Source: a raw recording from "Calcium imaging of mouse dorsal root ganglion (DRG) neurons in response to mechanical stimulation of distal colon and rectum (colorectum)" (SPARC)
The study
The authors record sensory neurons in thoracolumbar and lumbosacral DRGs still connected to the colorectum ex vivo (32–34°C Krebs solution), to characterize their responses to mechanical and chemical stimulation of the colorectum and map where they lie.

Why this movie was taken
It is one of many routine recordings, not chosen for what it shows. It films the T13 ganglion of mouse 20200923 (saline group; sex and age not given). The stimulus, read from the file name, is graded colorectal distension (15 to 60 mmHg steps); onset times are not recorded. VGLUT2 sensory neurons express GCaMP6f (brighter when calcium rises); only a small share of a ganglion's neurons serve the colon. Left: widefield fluorescence, reduced in size. Right: same field, aligned, showing each spot's rise over baseline relative to its surroundings (black none, white 10%), lightly smoothed in space and time; it hides field-wide changes, and focus shifts, movement or debris can light it up. Rings or crescents there when tissue shifts are probably dust. One frame in 7 of 1225 was kept (175), so brief events can be missed. No time stamps (complete recordings of this series last about 30–35 s); scale unknown.

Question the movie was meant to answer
Do any neurons in this ganglion change their calcium signal during colorectal distension, and if so which, when and for how long?

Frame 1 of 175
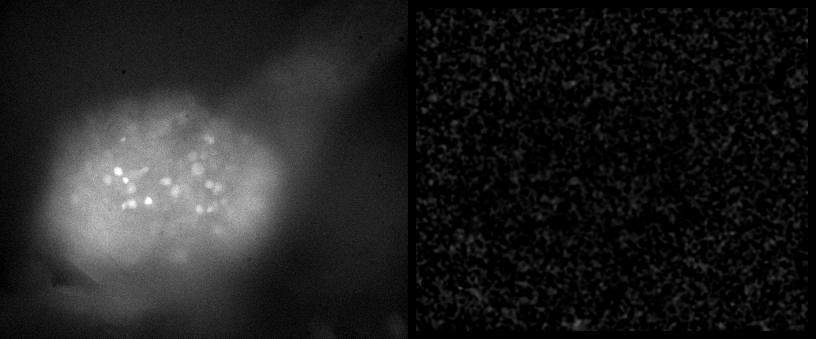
The T13 ganglion houses the cell bodies of sensory neurons whose axons run out to the body and inward to the spinal cord; here it appears as a rounded mass of somata continuous with a paler nerve or root trunk. The few T13 neurons that serve the colon usually reach it through the splanchnic nerves. From other work, stretch of the gut wall opens mechanically gated channels in their endings, and the resulting spikes travel up the axon and can invade the soma, where voltage-gated channels admit calcium. GCaMP6f in VGLUT2 neurons turns that entry into brightness, so graded distension should reveal stretch-sensitive cells and, through the step at which each joins, hint at its threshold.

At present the ganglion shows no detectable response: the change map holds only fine-grained noise, with no soma-sized rise. About twenty somata already stand out against the diffuse glow of out-of-focus neighbours. Their steady brightness could mean strong GCaMP expression, a position near the focal plane, or raised resting calcium, perhaps in cells stressed by dissection; one frame cannot separate these, and brightness alone does not make them colonic afferents. Whether distension has begun is unknown.

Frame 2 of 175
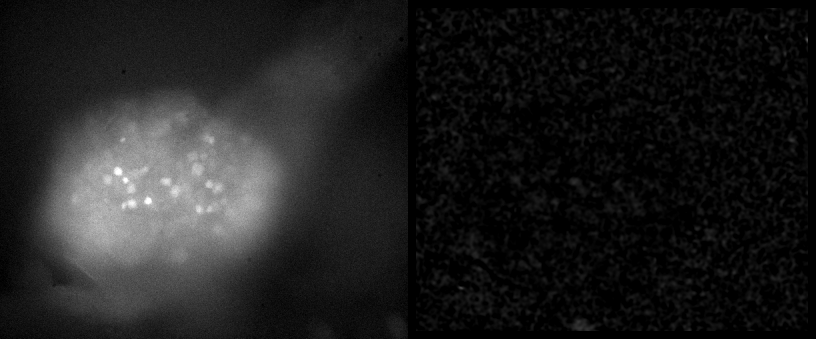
The ganglion stays quiet over this step: no neuron shows a calcium rise that clears the noise, and the same bright somata hold their places and brightness. If the recording has the usual length, only about 0.2 s has passed. GCaMP6f can begin to brighten within that time during a burst of spikes, so the visible cells probably had no strong burst, though a few spikes could go undetected.

One faint, roughly soma-sized patch near the middle of the ganglion sits over or beside an already bright cell and was just perceptible before. It is barely above the background and has not clearly grown, so it is not a response. Because the map is smoothed in time, its persistence is weak evidence; slight focus drift or a small calcium fluctuation could explain it. The silence may mean that distension has not started, or that the pressure is still below these cells' thresholds, or that few of them serve the colon.

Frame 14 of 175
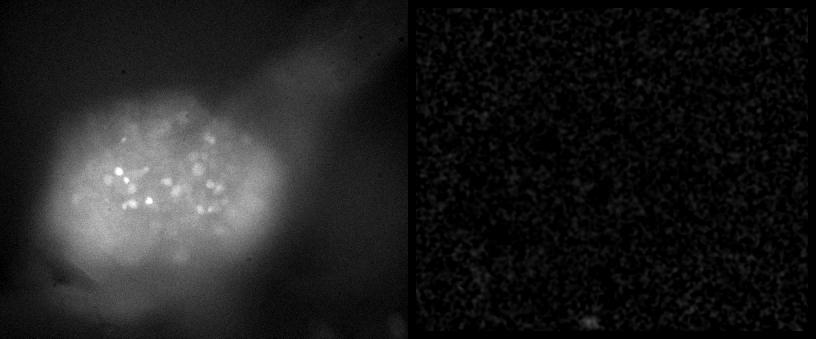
The ganglion remains at rest for roughly two more seconds, if the recording has the usual length: no soma shows a calcium rise above the noise, and the bright neurons keep their steady glow. A strong burst lasting through part of this window should have left a visible rise, because GCaMP6f takes some hundreds of milliseconds or longer to dim after firing. The in-focus cells therefore probably did not fire strongly, though sparse spikes or activity in deeper cells could be missed.

The faint patch in mid-ganglion wavers and sinks toward the background instead of building, which weakens the idea of a calcium fluctuation there. The most persistent spot lies beyond the ganglion's edge, away from any visible soma, so it is more likely debris or slight tissue movement than a neuron. Colonic afferents with higher thresholds could still be silent here, or distension may not have begun; the silence cannot tell these apart.

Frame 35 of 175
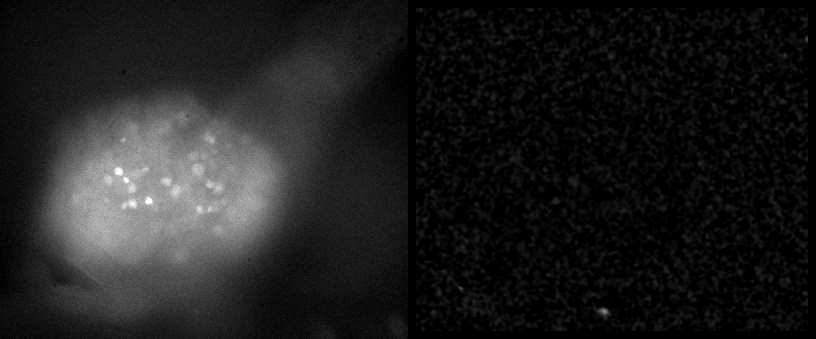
The ganglion's neurons stay essentially quiet for roughly another four seconds: no soma shows a sustained calcium rise. At the end, a faint soma-sized patch appears over one of the brightest mid-ganglion cells. It is barely above the noise and was not clear just before, so it could be the start of a weak calcium rise or a small shift of a bright cell against dimmer surroundings. If spikes are now reaching that soma, calcium should build there over the next frames.

The strongest spot, outside the ganglion, creeps steadily toward it while brightening. A soma fixed in the tissue would not travel alone past still neighbours, so this supports drifting debris rather than a neuron. A thin streak along the fold at the ganglion's margin also flickers, suggesting the tissue edge moves slightly. Distension could tug on the attached nerves, but bath flow or drift could do the same, so this does not date the stimulus.

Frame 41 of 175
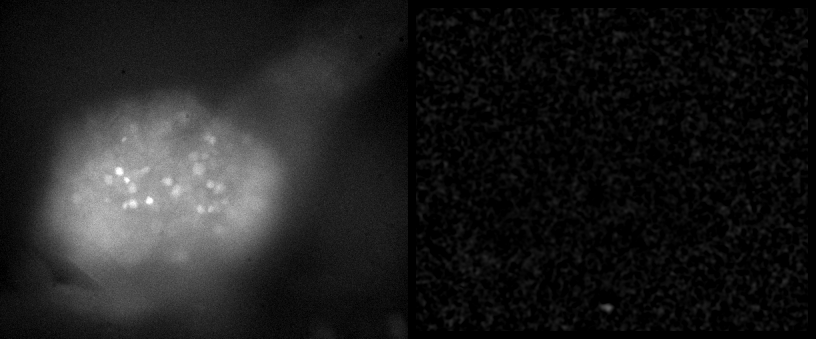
The ganglion returns to featureless rest: the possible calcium rise over the bright mid-ganglion neuron does not build. Its faint patch lasts only a few frames and is lost in the noise after roughly half a second, while the soma keeps its steady glow. Sustained firing, as expected from a colonic afferent that keeps discharging through a held pressure step, should have made calcium accumulate there. The soma's brightness had risen by only about 0.5% over its surroundings, whereas in a closely related mouse preparation one spike usually raises somatic GCaMP6f by more than 3% and the signal takes 1–2 s to clear (PMC6513768). Noise or a slight shift of a bright cell is therefore likelier than even a few spikes, and I would not count this neuron as a responder.

The marginal streak also fades, a little later, and the bright somata appear displaced together by a trace, which favours small tissue movement. The spot outside the ganglion edges onward and dims slightly, still behaving like debris. No visible neuron has yet shown a convincing distension response; whether the stimulus has begun remains unknown.

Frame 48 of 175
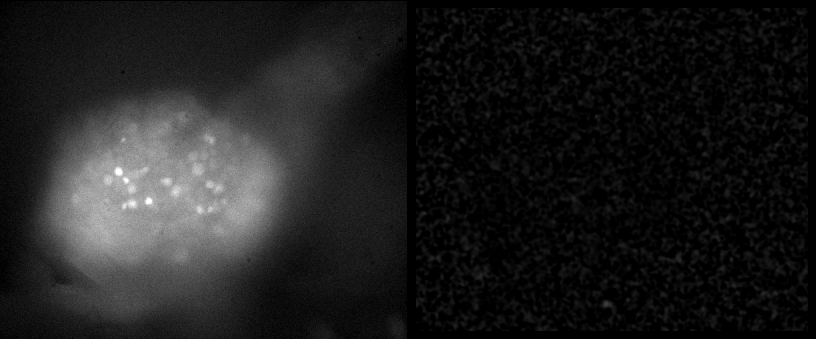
The ganglion stays at rest for a little over another second, if the recording has the usual length: no soma shows a calcium rise that outlasts the noise. The bright mid-ganglion neuron that flickered earlier does not brighten again, which further weakens the case that it was starting a maintained discharge. If pressure is already being held in the colon, the in-focus cells are not firing strongly enough to load their somata with detectable calcium. They may have higher thresholds or serve other targets, or the first step may not have arrived.

The bright somata shift together very slightly while keeping their spacing, so the tissue is probably moving as a whole; that is too small and nonspecific to mark the start of distension. The spot outside the ganglion fades unevenly. Losing signal is not by itself evidence against calcium, but its earlier travel and its position away from any visible soma still favour debris.

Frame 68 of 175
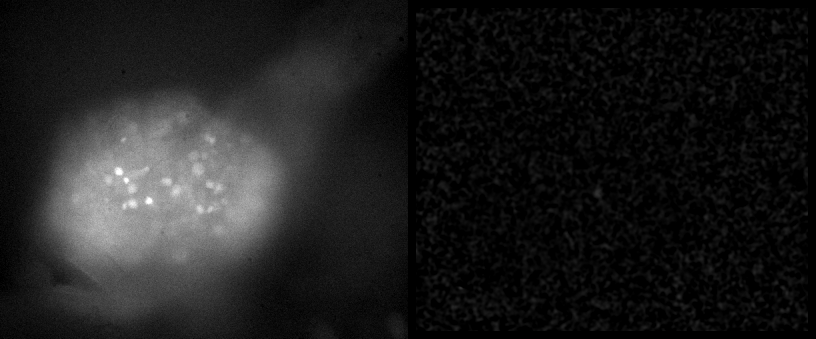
A neuron near the middle of the ganglion now produces a brief calcium transient, the first credible activity so far. A little over a second into this interval, if the recording has the usual length, a compact, soma-sized rise climbs within about half a second to roughly 6% above its surroundings. It then fades smoothly, losing half its height in about 0.7 s and nearly all of it in about 1.5 s. In a closely related preparation one spike usually raises somatic GCaMP6f by more than 3%, and the signal clears in 1–2 s (PMC6513768). One spike or a short burst, followed by calcium clearance, would therefore explain this event.

About two seconds after that first crest, the same spot begins to brighten again. Return to a fixed position favours a cell over drifting debris, and no matching dark edge appears, so tissue movement is unlikely. The rise lies beside a brighter soma that stays steady, so a dim neighbour is the probable source. Such intermittent firing could still be spontaneous; it does not resemble sustained discharge during held pressure. The other visible somata stay quiet, while the spot outside the ganglion fades away.

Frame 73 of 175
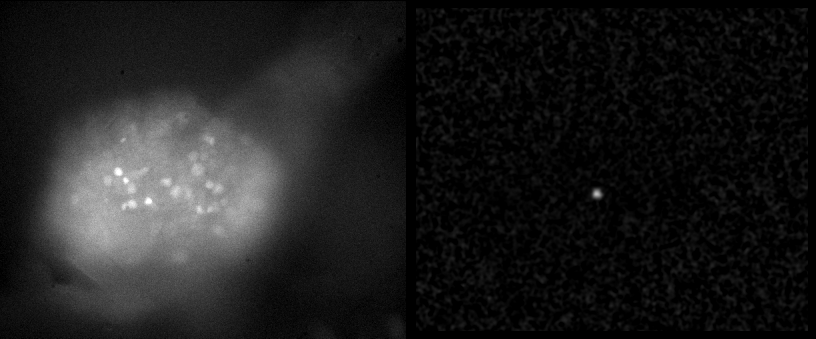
One mid-ganglion neuron is now firing strongly enough to load its soma with calcium, the first convincing response here. Over about a second, if the recording has the usual length, its rise climbs steeply to roughly 12% above its surroundings, about twice the height of its earlier brief transient, and flattens only in the last fraction of a second. The cell, dim at rest, now shows faintly beside the brighter soma noted before, so the source is that neighbour. The compact, fixed rise, with nearby somata steady and no paired dark-bright edge, argues against movement or drifting debris.

The probable cause is a train of spikes invading the soma: voltage-gated channels admit calcium faster than it is cleared, and each spike adds to what the previous ones left behind. The flattening shows entry slowing toward the rate of clearance, but it is too short to tell a crest from a plateau.

A single responder among silent neighbours fits a rare colonic afferent reaching threshold, but without stimulus timing, spontaneous firing remains possible.

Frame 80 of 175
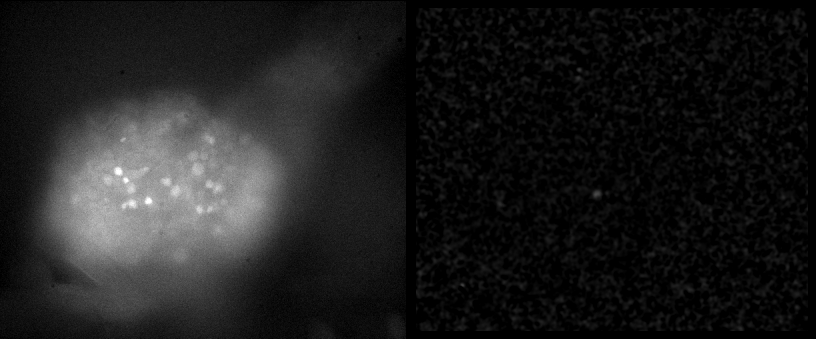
The responding mid-ganglion neuron is now recovering: its firing has probably stopped or slowed sharply, so calcium is removed faster than it enters. The rise over its soma falls smoothly at one fixed position, losing about half its height in about a second if the recording has the usual length, then more slowly, and remains clearly above the noise. Such a gradual decline suits calcium being pumped out or taken into internal stores, plus GCaMP6f's own unbinding, and supports a neural transient over tissue movement, since neighbouring somata stay put. It is only a little slower than the fall of the cell's first, smaller transient, so few new spikes need be arriving.

A slowly adapting colonic afferent under steady pressure would normally keep its calcium raised; this course better fits a single burst, from a rapidly adapting ending, a brief pressure change or spontaneous firing. No other visible soma joins in, so recruitment by a rising stimulus is not seen.

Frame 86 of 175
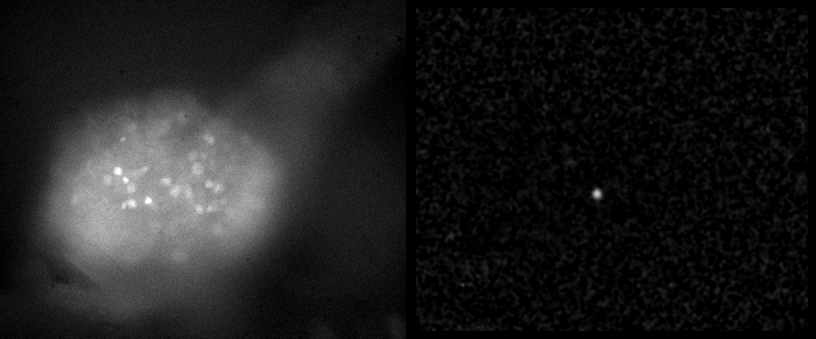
The mid-ganglion responder is firing again: new calcium entry overtakes clearance before the soma has fully recovered. Its residual rise barely changes for about the first 0.4 s, if the recording has the usual length, then climbs steadily for about 0.8 s to more than twice that level and is still rising. A second spike train adding calcium to what remained from the first would do this. The same dim cell brightens beside its steady neighbour, at a fixed position and without a dark-bright edge, so movement is unlikely.

My earlier single-burst reading was too simple: this neuron discharges repeatedly. A colonic afferent could do so if pressure stepped up, but rhythmic spontaneous firing would look similar without a pressure record. Contraction of the gut wall against the distension could also drive it, though a closely related preparation kept the smooth-muscle relaxant nifedipine in its bath (PMC6513768); if that was done here, strong contractions are unlikely. A very faint patch elsewhere in the ganglion brightens during the second half of the interval and is too close to noise to count as a second responder.

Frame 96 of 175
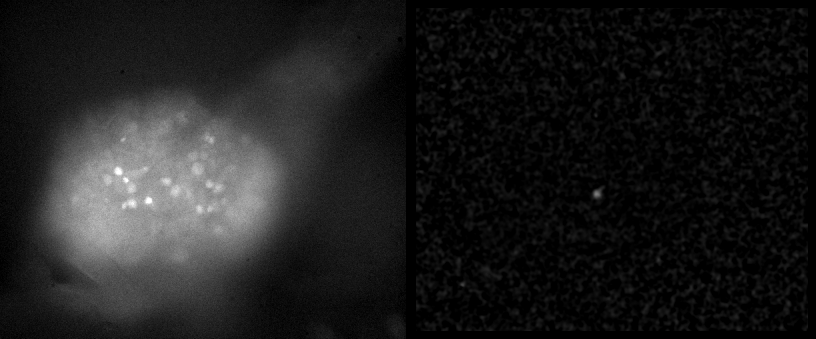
The responding mid-ganglion neuron keeps its calcium high for about another second, if the recording has the usual length, then begins to recover. Its rise is near its crest at the start of the interval, so the climb I called ongoing had almost finished. It sags modestly over roughly 0.5 s, rebounds to about its earlier height, then declines over the last 0.9 s to about 60% of that, still clear of the noise.

The rebound suggests a further short spike burst arriving before calcium was cleared. The dip is shallow, however, so uneven firing within one longer train is equally plausible. The final fall means clearance again outpaces entry. The faint sliver beside the soma at the end is too weak to identify as a process or second cell.

Repeated bursts in one cell could reflect changing pressure or intrinsic rhythmic firing, or small gut-wall contractions if the bath left the muscle able to contract. The other faint patch noted before has sunk back toward the noise, so no second neuron has joined.

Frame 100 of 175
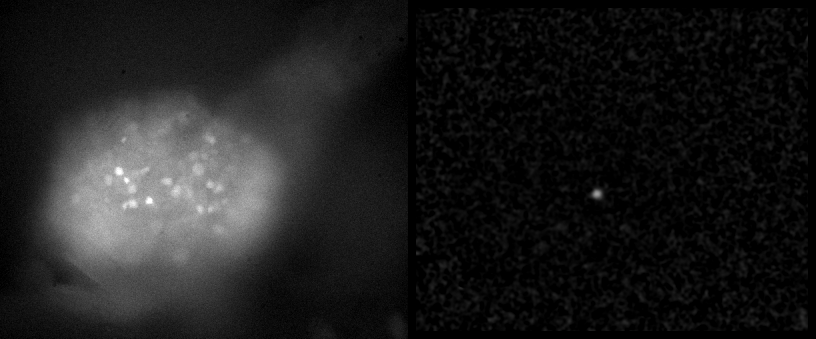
The responding mid-ganglion neuron is reloading with calcium, so another spike burst has probably begun before the last one was cleared. Its residual rise levels off or dips slightly for about the first 0.4 s, if the recording has the usual length, then climbs over a similar time to well above its starting level, with no crest yet visible. Smoothing in time blurs the exact onset.

Each renewed entry starts from leftover calcium, so soma brightness reflects both current and recent firing and cannot be read as spike rate. This repeated discharge makes a single brief response to one pressure change less likely. An afferent driven by successive pressure changes, or by residual gut contractions if the muscle was not fully relaxed, would fit, as would intrinsic bursting; the movie cannot separate them.

The sliver beside the soma fades while the cell brightens, so it was probably noise rather than a process. No other visible soma joins in, and the faint speck near the ganglion's folded margin nearly disappears.

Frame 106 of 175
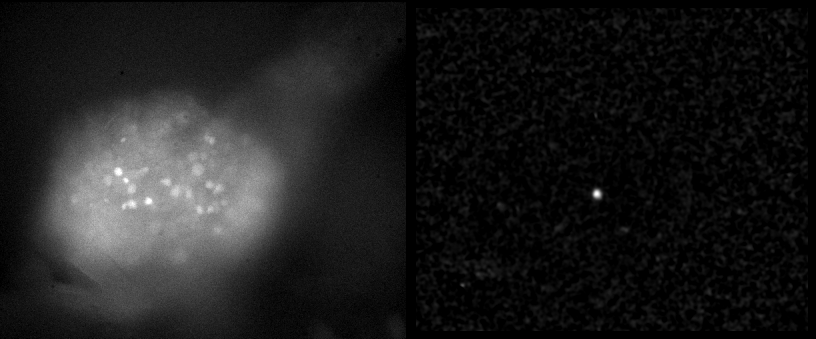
The responding mid-ganglion neuron loads its soma with more calcium as the latest burst continues. If the recording has the usual length, its rise climbs quickly over about the first 0.6 s, then holds near 16% above its surroundings to the end of this roughly 1.2 s interval. The same levelling appears in the raw fluorescence, so it is real rather than a limit of the map's scale: calcium entry and clearance have come close to balance, which requires continued spiking, because the cell's earlier rises fell by half within about a second once firing eased.

The same compact source grows brighter without travelling, which again favours one firing cell. A stronger or longer spike train, added to calcium left from the previous one, would explain the climb; whether colonic pressure drives it stays open.

Faint soma-sized patches emerge late at three other places in the ganglion, each only about 2–3% above its surroundings, while a speck brightens by the folded margin. Weak calcium rises in other cells are possible, but slight movement or a focus change could produce changes this small, so I would not yet count them as recruited neurons. Such movement could accompany distension, but it does not date the stimulus.

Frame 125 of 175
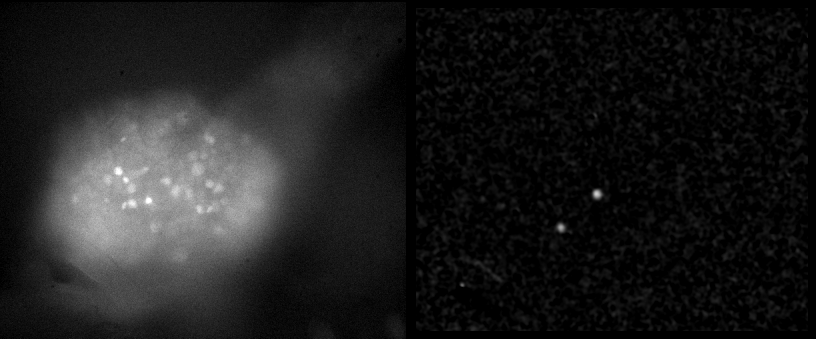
A second neuron has probably begun firing while the first keeps discharging at a lower rate. A dim soma nearer the folded margin than the first responder gains a compact calcium rise that emerges early in this roughly 3.5 s interval (if the recording has the usual length), wavers near 6% above its surroundings, then strengthens late to about 10%. It stays in place without a paired dark edge, so a cell is likelier than movement. One faint patch noted last time lay at this spot and may have been an early, weak burst.

The first responder crests early at about 18%, then declines slowly, losing less than a third of its rise. Its earlier falls were faster, so spikes probably still arrive, less often than before, as in an adapting afferent.

A third patch, on the side of the ganglion away from the nerve trunk, swells to about 5% in mid-interval and recedes; it too was faintly present last time and is a possible weak responder. Another, on the first responder's side away from the fold, twice reaches 4–5% for under a second. That exceeds what quiet parts of the ganglion show, but the tissue is shifting slightly, so I would leave it open.

A second cell starting about ten seconds after the first would fit graded distension recruiting a higher-threshold afferent, but independent spontaneous firing remains possible.

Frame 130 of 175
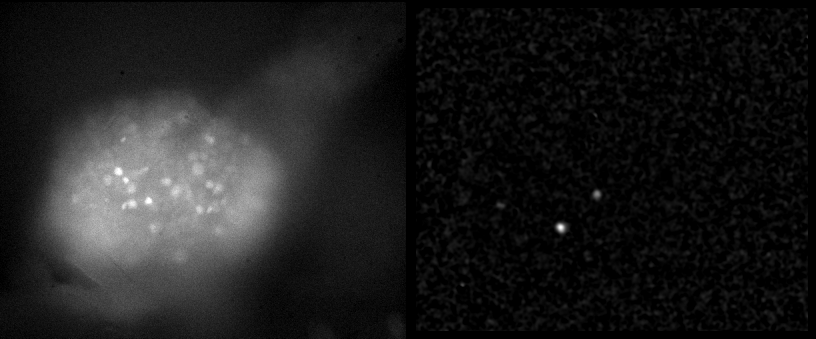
The two active neurons now head in opposite directions: the second fires hard while the first recovers. Over roughly a second, if the recording has the usual length, the dim soma nearer the folded margin gains calcium steadily, from about 10% to 14% above its surroundings in the raw fluorescence, with no sign of levelling. This sustained climb at a fixed position strengthens the case that it is a real second responder; calcium entry must be outrunning clearance throughout, so spikes are probably arriving continuously or in close succession. The first neuron loses about a third of its rise, faster than in my last note, so its spikes have probably stopped or become sparse and clearance dominates.

Opposite changes in nearby cells are hard to blame on a shared focus shift. If both serve the colon, they could differ in threshold, adaptation or which stretch of gut wall they sense; independent spontaneous bursts remain possible.

The third patch, on the far side of the ganglion from the nerve trunk, recovers from about 3% to about 4% at the same spot. A weakly firing cell would do this, but the change is too small to settle it. The fold's streak fades.

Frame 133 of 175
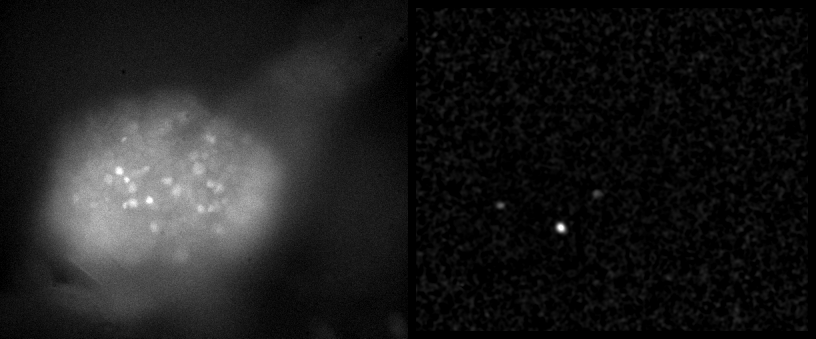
The second neuron is still taking in calcium faster than it clears it, while the first goes on recovering and a third cell is probably firing weakly. Over roughly 0.6 s, if the recording has the usual length, the second soma's rise reaches the map's ceiling; in the raw fluorescence it is still climbing, to about 17% above its surroundings. The same soma is now distinct in the raw image, which supports a real cell. The first neuron steadily loses about a third of its remaining rise with no rebound, as expected once spiking has stopped or nearly so and clearance runs unopposed.

The third patch, on the side of the ganglion away from the nerve trunk, becomes brighter and more compact without moving, reaching about 6%. A focus change should not brighten one spot while another falls, so a weak responder is now plausible, although no clear soma underlies it. Its late start beside the second neuron's would suit recruitment by rising pressure, but without a pressure record, independent firing fits too.

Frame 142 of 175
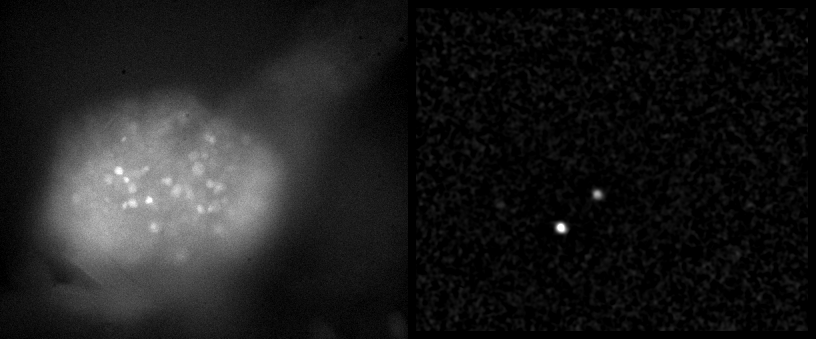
The first neuron fires again while the second goes on accumulating calcium, so both colonic-afferent candidates are now active together. If the recording has the usual length, the first soma's leftover rise climbs quickly over roughly 0.6 s, then more slowly over the next second, to about twice its starting level without clearly cresting. New spikes must have reopened calcium entry, so the cessation I inferred was only a pause between bursts. The second soma sits at the map's ceiling, but its raw fluorescence keeps rising smoothly, from about 17% to 23% above its surroundings, without the dips seen in the first. Its spikes therefore probably arrive steadily enough to keep entry ahead of clearance.

The third patch loses about half its rise within roughly 0.6 s, then stays at about 3%, still above the noise. A short burst in a deeper or dim cell, with calcium only partly cleared, could do this.

Steady loading in one cell beside bursting in another would suit afferents with different adaptation or receptive fields under distension; independent spontaneous activity remains possible.

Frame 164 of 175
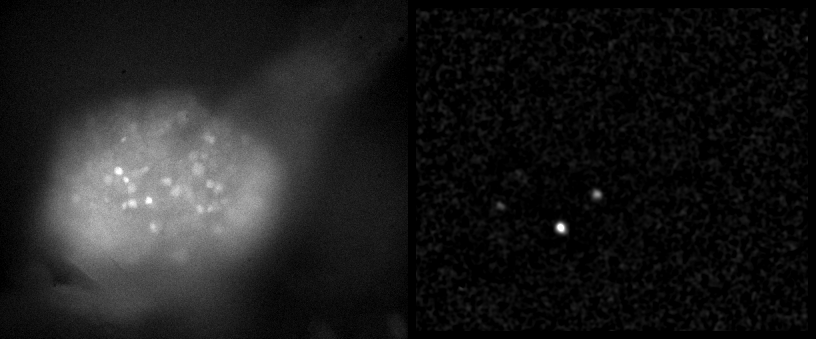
The second neuron's calcium crests and starts to fall while the first waxes and wanes. The map is at its ceiling over the second soma, but the raw fluorescence is not: if the recording has the usual length, its rise grows to nearly 29% above its surroundings in about 1.5 s, holds for about 1.5 s, then drops to about 22% in the last second. Its firing has therefore probably slowed, after some eight seconds of nearly continuous loading. A slowly adapting afferent whose rate declines could do this, as could a falling pressure; the movie cannot tell.

The first soma loses about a quarter of its rise over roughly 0.9 s, climbs to a broad crest over the next 1.5 s, and falls again in the last 0.7 s. Calcium never clears fully, so successive spike bursts, or one train of uneven rate, probably top it up. Its crests have come roughly two to four seconds apart, with one longer gap, so any rhythm is loose. Intrinsic bursting is one explanation; small gut contractions are another, less likely if the bath held nifedipine, as in a closely related preparation (PMC6513768).

The third patch strengthens slowly at the same spot, from about 3% to nearly 6%, so a weakly firing or deeper neuron remains plausible. A diffuse smudge near it keeps slight focus change as an alternative.

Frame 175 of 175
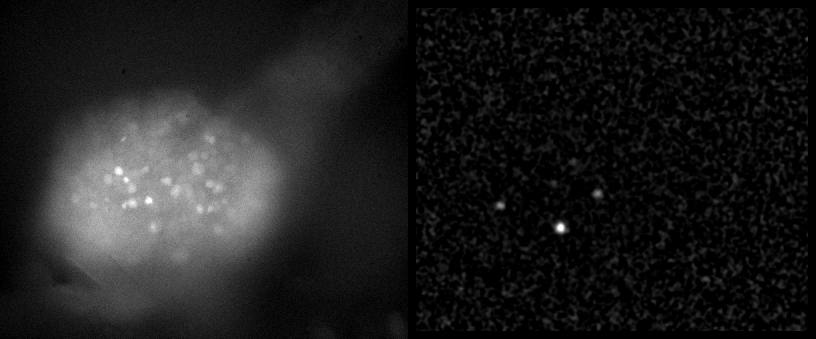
Three probable neurons are still loaded with calcium when the recording ends. Over about two seconds, if it has the usual length, the second responder eases from about 22% to 19% above its surroundings. That is much slower than the drop just before, so it probably still discharges, at a reduced rate. The first declines modestly overall, with two small rebounds that suggest further brief spike bursts, and remains well above the noise. The third patch strengthens at its fixed spot to nearly 10%, mostly in the middle of the interval, then holds, while the diffuse smudge near it fades; a small soma is now just visible there in the raw fluorescence. That makes a focus change unlikely and a neuron probable. Fainter flecks in the last frame come with a coarser noise background, so I would not count them.

Two convincing responders and one probable one, starting at different times among mostly silent somata, fit sparse colonic afferents with different thresholds and adaptation. No cell returns to baseline by the end, so the response durations are minimums. Without a pressure record, or recovery after deflation, independent spontaneous firing cannot be excluded.

